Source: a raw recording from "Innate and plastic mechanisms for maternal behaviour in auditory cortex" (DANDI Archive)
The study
The authors image calcium in excitatory or inhibitory neurons of the auditory cortex of female mice while playing pure tones, recorded pup distress calls or calls morphed in tempo, and ask how much of the cortex's sensitivity to pup calls is innate and how experience with pups and oxytocin shape it.

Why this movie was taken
It is one of many recordings, here the baseline of a pup-naive virgin female (C57BL/6) before co-housing with a mother and litter; the same mouse was also imaged at later stages. In vivo two-photon imaging of a calcium indicator (type not recorded) in excitatory neurons; a cell brightens as calcium rises with firing. One grey panel. Prototypical calls (most common interval between syllables) and non-prototypical calls were played; the file name lists j1a and j3a (non-prototypical) and j8a (prototypical), but sound times are not stored, so brightening cannot be tied to a call. Excerpt: raw frames 906-1139 of 1220, about 3.9 frames/s, 0 to 59.14 s. Running mean of 3 frames (0.8 s), slight smoothing, fixed contrast, 1.5-fold enlargement; no motion or bleaching correction. Scale not recorded; the view may be rotated or mirrored.

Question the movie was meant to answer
Which excitatory cells, if any, change brightness while pup calls are played to a pup-naive female, and when?

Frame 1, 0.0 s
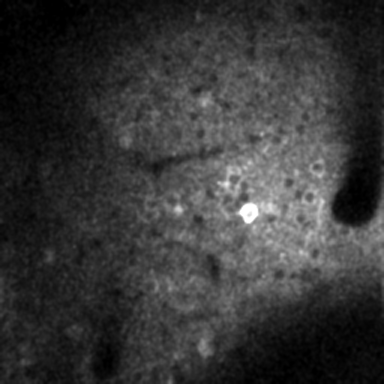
This is a living patch of auditory cortex, probably layer 2/3, in which excitatory neurons carry a calcium indicator. When such a neuron fires, voltage-gated channels admit calcium, the indicator brightens within a fraction of a second, and the signal decays over a second or so as pumps and buffers clear the ion. A slow rise and fall therefore stands in for brief spikes. The recording asks which of these cells respond to pup calls before the female has any experience with pups; in other work, pup-naive virgins' responses are generally tuned narrowly around prototypical calls.

At this moment most of the population looks quiet. Several somata appear as thin rings around dark nuclei, as expected when the indicator stays in the cytoplasm, and many others are only dark holes in a diffusely glowing neuropil of dendrites and axons. One soma far outshines its neighbours, with only a slightly dimmer centre. It may be firing, or it may simply hold a lot of indicator or have chronically high calcium; only a change over time can separate these. Blood vessels, which contain no indicator and absorb light, probably account for the large dark trunk beside the ringed cells, the thin dark branch and the broad shadowed margin, where activity will be hard to detect.

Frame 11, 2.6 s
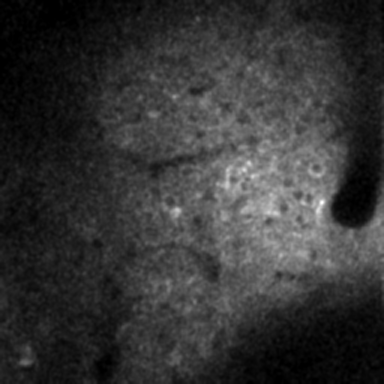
The brightest neuron had been firing and is now clearing its calcium: by 1.3 s its soma has dimmed from a nearly filled disc to a modest ring, while neighbouring rings hold steady. This settles the earlier doubt, since a stably overloaded or indicator-rich cell would not fade this way.

As it decays, other elements become active. A thin, tapering process beside the large vessel lights along its length by 0.5 s, stays bright to about 1.3 s, then fades. It is probably a dendrite of a neuron whose soma lies outside this plane, invaded by back-propagating spikes or a local dendritic calcium event. Around 1.3 s, a bead and short branches flare next to the clustered ringed cells and fade within a second, probably other neurites. Activity is thus sparse and staggered.

By 2.6 s the tissue has probably shifted in depth, because many somata change together, so the first neuron's final disappearance is not all calcium decay.

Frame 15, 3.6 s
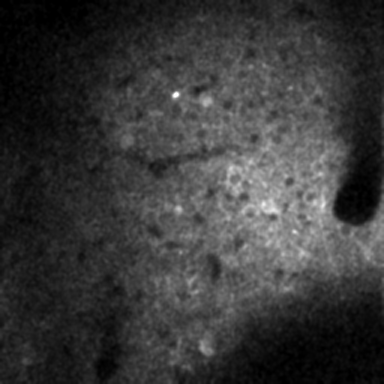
The cortex slips briefly out of the focal plane and comes back, so the somata change together without firing. Three dim somata that had been steady lose about half their contrast by 2.6 s and regain it by about 3.6 s. The ring that emerges below the clustered cells by 3.1 s is the first bright neuron seen again, now nearly emptied of its extra calcium. The return is not exact: a ringed soma near the large vessel stays fainter than before, so the plane now cuts a slightly different level, perhaps after a movement of the animal.

A compact spot beside a small vessel does something else. It appears at 2.8 s, is intense by 3.1 s and holds to 3.6 s, yet it was dark in the first two seconds, before the slip. It is far smaller than a soma and is probably a dendrite cut across as calcium enters, although the residual shift could have helped to expose it.

The process beside the large vessel loses brightness smoothly through the slip, from 1.0 s to 3.6 s, as a dendrite clearing calcium would.

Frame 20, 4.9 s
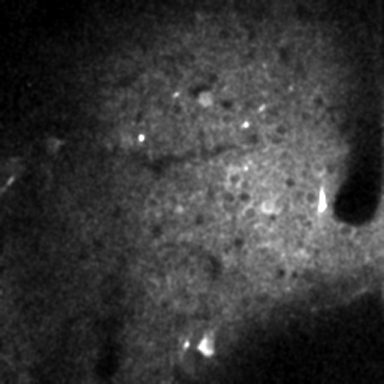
Several neurites and one soma take up calcium within about a second, while the tissue has settled. The soma at the shadowed margin rises from a dim disc to an intense, angular body between 3.6 and 4.6 s, and a spot beside it peaks at the same time. The process beside the large vessel brightens again, to its highest level yet at 4.9 s. Two aligned beads beyond the tip of the branching vessel light in step near 4.6 s, and another compact element near that vessel follows.

The diffuse neuropil glow also rises by about a tenth and peaks near 4.1 s. That would fit many fine dendrites and axons becoming active together, spontaneously or after a sound. Nuclei, vessels and an inactive soma keep their contrast from 3.6 s, so firing explains these risings better than a plane sweeping through them, though a slight residual movement cannot be excluded.

The first compact spot does the reverse and loses half its brightness by 4.9 s, as calcium clearance would produce. Its fast rise and slow fall now make it a probable dendritic event.

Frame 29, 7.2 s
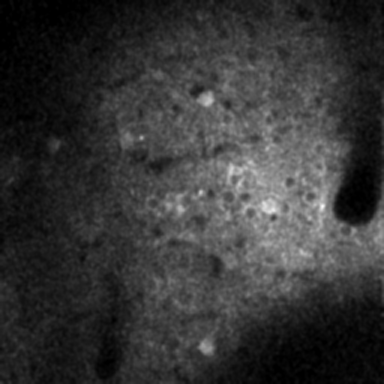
An excitatory neuron next to the stem of the branching vessel, far from the large vessel and its ringed cells, fires here. Between 5.1 and 5.6 s it brightens abruptly as a branched patch: bright cytoplasm around a dark nucleus, squeezed between other nuclei, with a thin process leading away along the branching vessel, probably its dendrite. It then fades over about 2 s, losing half its brightness in the first second. A fast rise and slower decay is what calcium entry and clearance give.

A separate bead on its other side peaks slightly later, near 6.1 s, and is nearly gone by 7.4 s. It could be a neurite of the same cell or of another one. The beads and branches that flared near 1.3 s, next to the clustered ringed cells, lie several cell widths away and one of them flashes again at 5.4 s, so they belong to something else.

The angular soma, its neighbouring spot and the process beside the large vessel dim over 1 to 2 s in place. Nuclei and vessels do not change, so clearance after the previous second's firing explains this better than drift.

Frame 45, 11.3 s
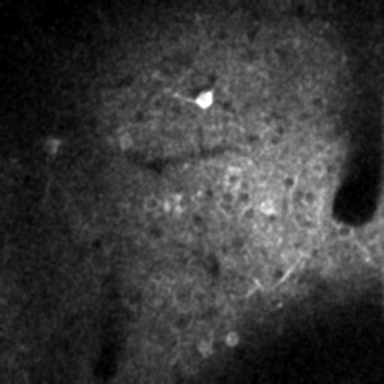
Two separate excitatory neurons fire in sequence, not together. The branched patch, first active at 5.6 s, fires again and much harder: it brightens by 7.9 s, peaks between 8.4 and 9.0 s along with the thin process running along the branching vessel, stays bright past 10 s and is nearly back to its starting level by 11.3 s. At its peak the bright parts merge into an angular body with a tapering dendrite, as a pyramidal soma would look, although a neighbouring cell could contribute. Such a slow fall suggests repeated spikes rather than a single brief burst.

As it declines, a soma beside a small vessel, steady until 10.8 s, doubles in brightness by 11.3 s and shows a tapering dendrite. A bead on that dendrite's path had flared at 10.0 s, ahead of the soma, so dendritic input or a local event may have preceded the burst. The soma keeps its place.

A second, smaller soma at the shadowed margin and several crossing neurites near it also brighten from 11.0 s. Nuclei and vessels are unchanged, so these are probably further active cells rather than a new section.

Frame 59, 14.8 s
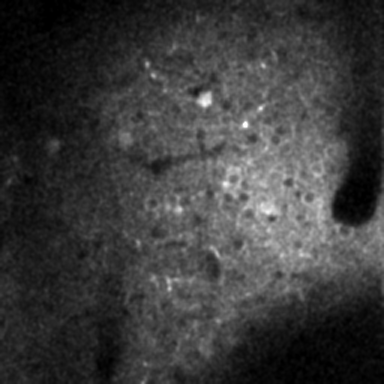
The neuron beside the small vessel finishes a burst and begins to clear calcium, with a renewed push on the way. Its soma and tapering dendrite are brightest at 11.8 s. The dendrite fades first, as its higher surface-to-volume ratio would allow, and the soma falls to about two thirds by 12.5 s. It then holds that level until 13.6 s before dropping to a dim disc at 14.3 s. The plateau suggests extra spikes; the final drop is steep enough that a small movement may have helped.

The second soma at the shadowed margin peaks at 11.5 s and then decays smoothly, halving in about a second, while the neurites beside it fade. That is the course of a single burst being cleared. The branched patch brightens again from 13.3 to 13.8 s, more weakly than before, so it too receives a few more spikes.

At 14.8 s many beads and short neurite segments light together, including the two aligned beads seen at 4.6 s, and the neuropil glow is rising by about a tenth. Nuclei and an inactive soma are unchanged, so a coordinated activation is more likely than a shift in depth.

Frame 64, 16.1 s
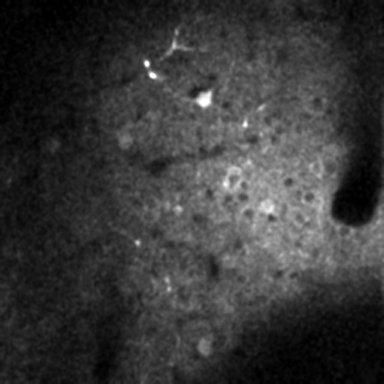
The excitatory neuron beside the small vessel probably fires a second burst. Its soma keeps its place and doubles in brightness from its low at 14.3 s to 15.6 to 16.1 s, when a thin process becomes traceable toward two beads. Those beads intensify steeply, reach their plateau by 15.4 s and stay bright, and a forked neurite beyond them builds from 15.1 to 16.1 s. The alignment and shared timing suggest that soma and beads belong to one neuron, with the fork perhaps a more distant dendritic branch, but a continuous link to the fork is not visible.

This burst is part of a wider activation. The neuropil glow peaks at 15.1 s, and a horizontal neurite, a tailed bead and the two aligned beads beyond the branching vessel peak between 15.4 and 15.6 s and then weaken in place, each at its own rate. Inactive nuclei and vessels keep their contrast throughout, so calcium entering many fine processes at nearly the same moment explains the scene better than fibres passing through the plane. A common input, an arousal change or a sound could synchronise them; the frames cannot choose.

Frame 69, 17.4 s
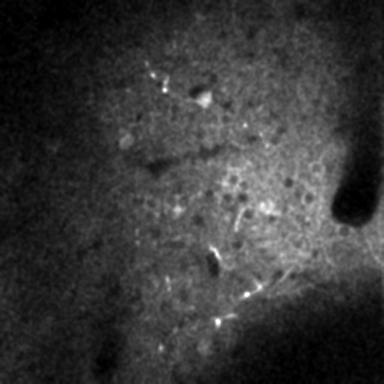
A new set of neurites takes up calcium just as the previous set clears it. From 16.9 s, a process hugging the oval vessel, a thin one beside a dark nucleus and beaded fibres along the shadowed margin brighten almost together, and all are intense by 17.4 s. Such a shared onset suggests branches of one or a few neurons. The vessel looks more sharply outlined because the neurite against it has lit; the vessel itself, the nuclei and the ringed cells do not change, so a shift in depth is unlikely to have exposed the whole group.

The neuron beside the small vessel is meanwhile recovering from its burst. Its forked neurite loses most of its brightness by 17.2 s, the two outer beads follow, and the soma falls by about a third. Fork and beads fall faster than the soma, as thin processes with a high surface-to-volume ratio should. A bead nearer the soma does the opposite, appearing at 16.9 s and becoming intense by 17.4 s, joined to the soma by a faint process. This may be a separate local event in another branch, or a neurite of a different cell.

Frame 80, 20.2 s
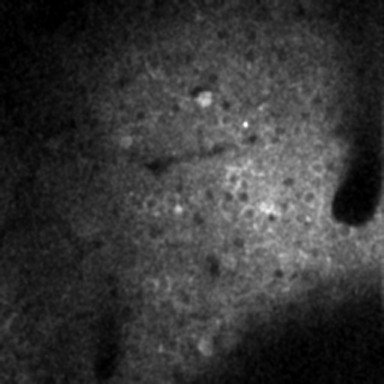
The neurites that lit together now clear their calcium in place. The fibres along the shadowed margin halve by 18.4 s, the bead at their end falls more slowly, and the process hugging the oval vessel holds a weaker level until 18.7 s before vanishing by 19.7 s. Their unequal rates and the unchanged nuclei and vessels fit clearance from branches of different thickness, perhaps with a few extra spikes, better than a plane sliding past them.

Beyond the branching vessel, the two aligned beads fire again. The brighter one rises from 18.2 s and is intense by 18.4 s, its partner peaks at 18.9 to 19.2 s, and both weaken by 20.2 s. They rose together at 4.6 s and at 15.4 s in the same places, so they are probably two points on one dendrite that is repeatedly active.

The neuron beside the small vessel has lost its dendritic beads by about 18.7 s, and its soma has fallen to little more than half its 16.1 s level, close to its usual brightness. That decay completes the second burst. What remains is a soma that is always fairly bright, from abundant indicator or a raised calcium level.

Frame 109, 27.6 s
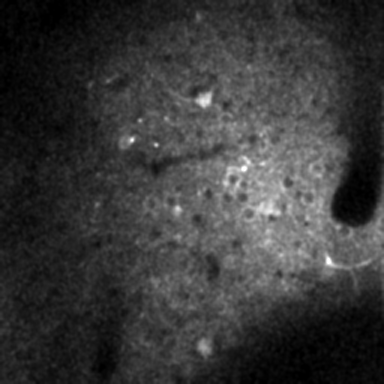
The neuron at the shadowed margin fires twice here. Its soma keeps its place, brightens abruptly from 21.5 s to a first peak at 22.0 s, falls by nearly half by 23.6 s, then climbs to a stronger peak at 24.6 s and is down to half by 26.4 s. Each rise takes about a second or less and each fall takes longer, as two spike bursts would produce. With its bright spell at 4.6 s, this is a repeatedly active cell.

Near the first peak, the two aligned beads beyond the branching vessel light once more, at 21.8 s, and four other compact neurite segments beyond that vessel flare together at 22.8 s. Most of these are gone by 25 s, one lasts to about 26 s, and nearby rings and nuclei persist, so dendritic calcium is likely, perhaps in branches of one or two neurons.

At 27.6 s a small angular body with a curved process, at the corner between the large vessel and the shadowed margin, is rising. Beads near the branching vessel's stem, the bead by the clustered ringed cells that flashed at 1.5 s, and the soma beside the small vessel with its thin dendrite brighten with it. Nuclei stay in place, so a coordinated burst is plausible. The curved process is not the straight one active earlier beside the large vessel, which stays dim.

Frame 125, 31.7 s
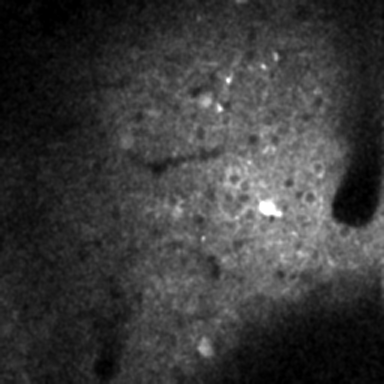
A new neuron fires hard at the end of this interval. A crescent-shaped soma, next to the place of the first bright neuron and well away from the branched patch, has been modestly bright and steady since the start. It begins to rise at 31.5 s and by 31.7 s is the brightest element in the tissue, its main body and side lobe merging into one saturated shape. Adjoining nuclei and the ringed pair keep their places, so a steep calcium influx from a spike burst fits better than drift. The decay has yet to be seen. The branched patch stays quiet.

The elements active at 27.6 s clear their calcium at different speeds. The scattered beads are mostly gone by 28.4 s, the soma beside the small vessel peaks at 28.2 s and is back to its usual level by 28.9 s, and the angular body with the curved process takes until about 31 s to fade. This sequence supports the coordinated burst. Another group of short neurites lights near 29.5 s with a small rise in neuropil glow, and most fade by 30.5 s.

At 31.7 s a row of beads near the small-vessel soma appears and the soma at the shadowed margin brightens moderately, so several cells may be recruited with the crescent soma.

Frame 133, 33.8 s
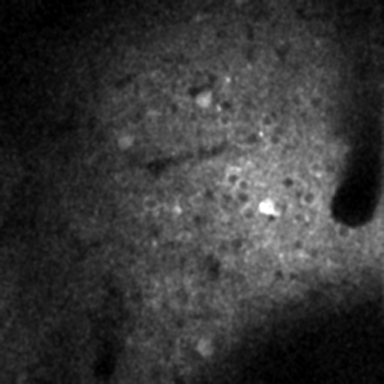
The crescent soma stays loaded with calcium for more than a second and is only now starting to clear it. This supplies the decay missing at 31.7 s and strengthens the case for a spike burst. It stays saturated through 33.0 s, hiding its true peak, then contracts by 33.5 s; the side lobe fades ahead of the main body, which is still very bright at 33.8 s. Such a long plateau fits repeated spikes, perhaps with buffering by the indicator. The lobe could be a thick dendrite, which would clear faster, or a second, less active cell.

Two beads near the soma beside the small vessel intensify together by 32.0 s, stay bright to 33.0 s and nearly vanish by 33.8 s. They rise with the crescent soma but clear sooner, as thin neurites do. They are probably branches of one dendrite sharing a calcium event. The small-vessel soma stays at its usual level meanwhile, so it need not be their owner, and no link to the crescent soma is visible. Nuclei and vessels are unchanged, so drift does not account for them. The shadowed-margin soma dims gradually after its moderate rise.

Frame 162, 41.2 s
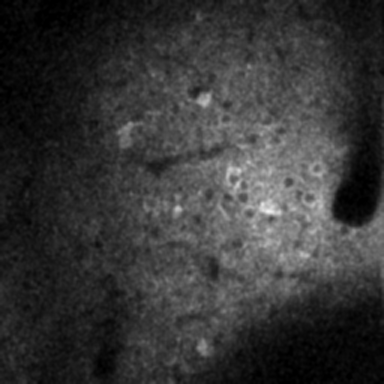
A neuron beside the branching vessel probably fires a brief burst, lighting its dendrite as well. At 38.7 s only a dim disc is visible there; by 39.9 s an intense tapering body on its edge sends out a process, and it peaks near 40.2 s. By 41.2 s both have collapsed to a faint outline in the same place, the body having lost half its brightness in about half a second. Because the outline remains and the vessel and nearby nuclei hold still, calcium entry and clearance fit better than drift. The dim disc beneath hardly changes and may be a separate soma.

Other flashes are staggered and local: neurites near the shadowed margin at 35.3 s, curved segments in the dim tissue far from the large vessel at 36.4 s, and a pair of beads with a thin process above the clustered ringed cells at 38.7 s. Each fades within a second or two in its place, as dendrites of different neurons firing at different times would.

The crescent soma dims by 34.8 s, rebrightens to a smaller peak near 35.8 s, probably from more spikes, then settles to its usual modest level by about 37.5 s.

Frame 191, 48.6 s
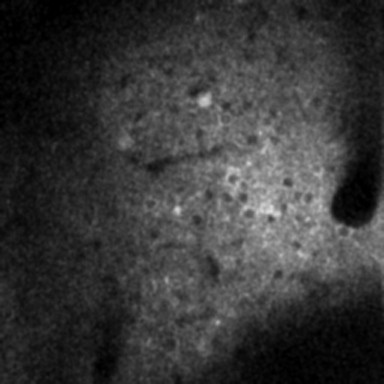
Separate sets of neurites, probably dendrites of different neurons, take turns carrying calcium while most somata stay quiet. Four short segments below the clustered ringed cells light together by 42.5 s, dim in place by 43.8 s and are gone by 45.1 s, while surrounding nuclei persist. That shared time course suggests back-propagating spikes in one or a few neurons. A two-beaded segment near the oval vessel follows, peaking at 45.6 s and decaying over about 2 s; it had also flared in the wider activation at 15.4 s.

From 46.1 s, a process hugging the oval vessel and two beaded fibres along the shadowed margin brighten, peak near 47.1 to 47.4 s and largely vanish by 48.6 s. They are the same elements, in the same places and at similar strength, as the group seen at 17.4 s. Vessels and nuclei did not change on either occasion, so repeated activity of one arbor, or of a few neurons with a common input, is the best reading.

The crescent soma stays modest and the branched patch quiet, and the neuron beside the branching vessel settles back to a dim disc.

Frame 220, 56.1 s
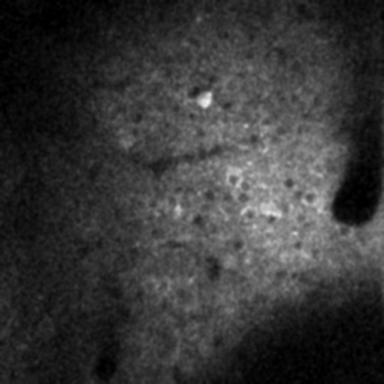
The ringed neuron next to the large vessel, probably the larger of the stable pair, fires twice, giving the clearest response in a ringed soma so far. Its cytoplasm brightens by 51.2 s, peaks at 51.7 s and dims by 52.2 s, then becomes far more intense by 53.2 to 53.5 s and falls back to a modest ring by 54.8 s. The nucleus stays dark and neighbouring nuclei keep their places, so calcium entry from a few spikes, then a stronger burst, fits better than drift.

The two aligned beads beyond the branching vessel light together again at 51.2 s and fade in place by 53.0 s, the brighter one rising weakly once more at 53.8 s. They have now lit in step at least five times, probably as parts of one dendrite. Short neurite segments flash at 53.5 s alongside the neuron's peak and largely fade by 54.8 s. They could be its dendrites or other cells', as no connection is visible.

Neither the branched patch nor the crescent soma shows a burst. The soma beside the small vessel brightens by 56.1 s to well above its usual level while that vessel remains visible, suggesting renewed firing.

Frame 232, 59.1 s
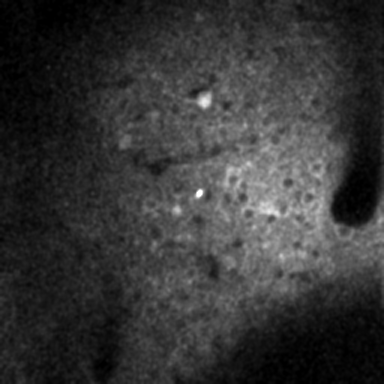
The neuron beside the small vessel does fire again, supporting the renewed burst suspected at 56.1 s. Its soma keeps its place, peaks at 57.1 s with a thin dendrite visible, then dims gradually through 59.1 s, as calcium clearance would produce. The two aligned beads beyond the branching vessel follow nearly the same course, peaking around 57.1 s and almost gone by 58.9 s. They lit at 51.2 s while this soma was at its usual level, so they more probably belong to another neuron that happens to be active now.

A separate compact element, beside the branched patch, starts later. It is still weak at 57.1 s, intense by 57.6 s, and only slightly weaker at 59.1 s. It also flared at 6.1 s, so it is probably a dendrite cut end-on, now carrying sustained calcium. The vessels and nuclei persist, favouring activity over movement.

The branched patch itself and the crescent soma stay modest. Activity remains sparse and mostly staggered to the end, but without sound times none of it can be called a pup-call response.

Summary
Excitatory neurons in this patch of auditory cortex mostly stay quiet, while a few fire in separate bursts. Spikes admit calcium, the indicator brightens, and clearance halves the signal in about 0.5 to 2 s. One soma is already loaded at 0 s and fades over about 2 s, leaving a dim ring. A branched patch, probably one pyramidal soma with its dendrite, fires near 5.6, 8.7 and 13.8 s and then shows no further burst. A different, crescent-shaped soma next to the first bright neuron fires hard at 31.7 to 33.0 s and weakly at 35.8 s. Other somata fire beside the small vessel (11.8, 16, 28.2 and 57.1 s), at the shadowed margin (4.6, 22.0 and 24.6 s; a second soma there at 11.5 s), beside the branching vessel (40.2 s) and in the ringed neuron next to the large vessel (51.7 and 53.4 s). Neurites also flash in local groups, some repeatedly in the same places. The tissue clearly slips out of plane only once, at about 2.3 to 2.8 s; afterwards inactive nuclei and vessels stay nearly constant, so most later brightenings are better explained by calcium than by drift.

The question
The movie answers this partly. It shows which cells probably fire and when, but not whether pup calls drive them. The strongest cases are the initially bright soma, the branched patch, the crescent soma, the neuron beside the branching vessel, the ringed neuron and the somata beside the small vessel and at the shadowed margin, because each rises or falls in place, with a slow decay, while its neighbours hold still. For the neurites, the same behaviour indicates calcium, but not which cells own them. Two moments stand out, near 4 and 15 s, when several elements light together and the neuropil glow rises by about a tenth. These could be sound-driven, spontaneous or linked to arousal or movement. Without sound times, none of these events can be called a call response, and prototypical and non-prototypical calls cannot be compared. One baseline excerpt also says nothing about experience.

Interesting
Two aligned beads beyond the branching vessel light in step at about 4.6, 15, 19, 22, 51 and 57 s, and their brightness is tightly correlated through the whole excerpt. They are probably two points on one dendrite, and the soma beside the small vessel is unlikely to own it, since it is near its usual level during several of these events. I am fairly confident of the pairing, not of the owner. A depth stack tracing the process would settle it, and sound times would show whether the repeats follow calls.

The soma beside the small vessel looks filled rather than ringed throughout and seldom becomes dim, yet it still gives clear bursts. Indicator may have entered its nucleus, which for GCaMP indicators can accompany overexpression and altered calcium dynamics (PMC9699699), or the plane may miss the nucleus. My confidence is low. A depth stack with a nuclear marker would distinguish these.

Neurites along the oval vessel and shadowed margin light as the same group near 17.4 and 47.2 s, at similar strength, while the surrounding structure does not change. One arbor reactivated is more likely than a depth revisited, but several neurons sharing an input would look alike. A calcium-insensitive structural marker imaged alongside, with movement recorded, would test this.

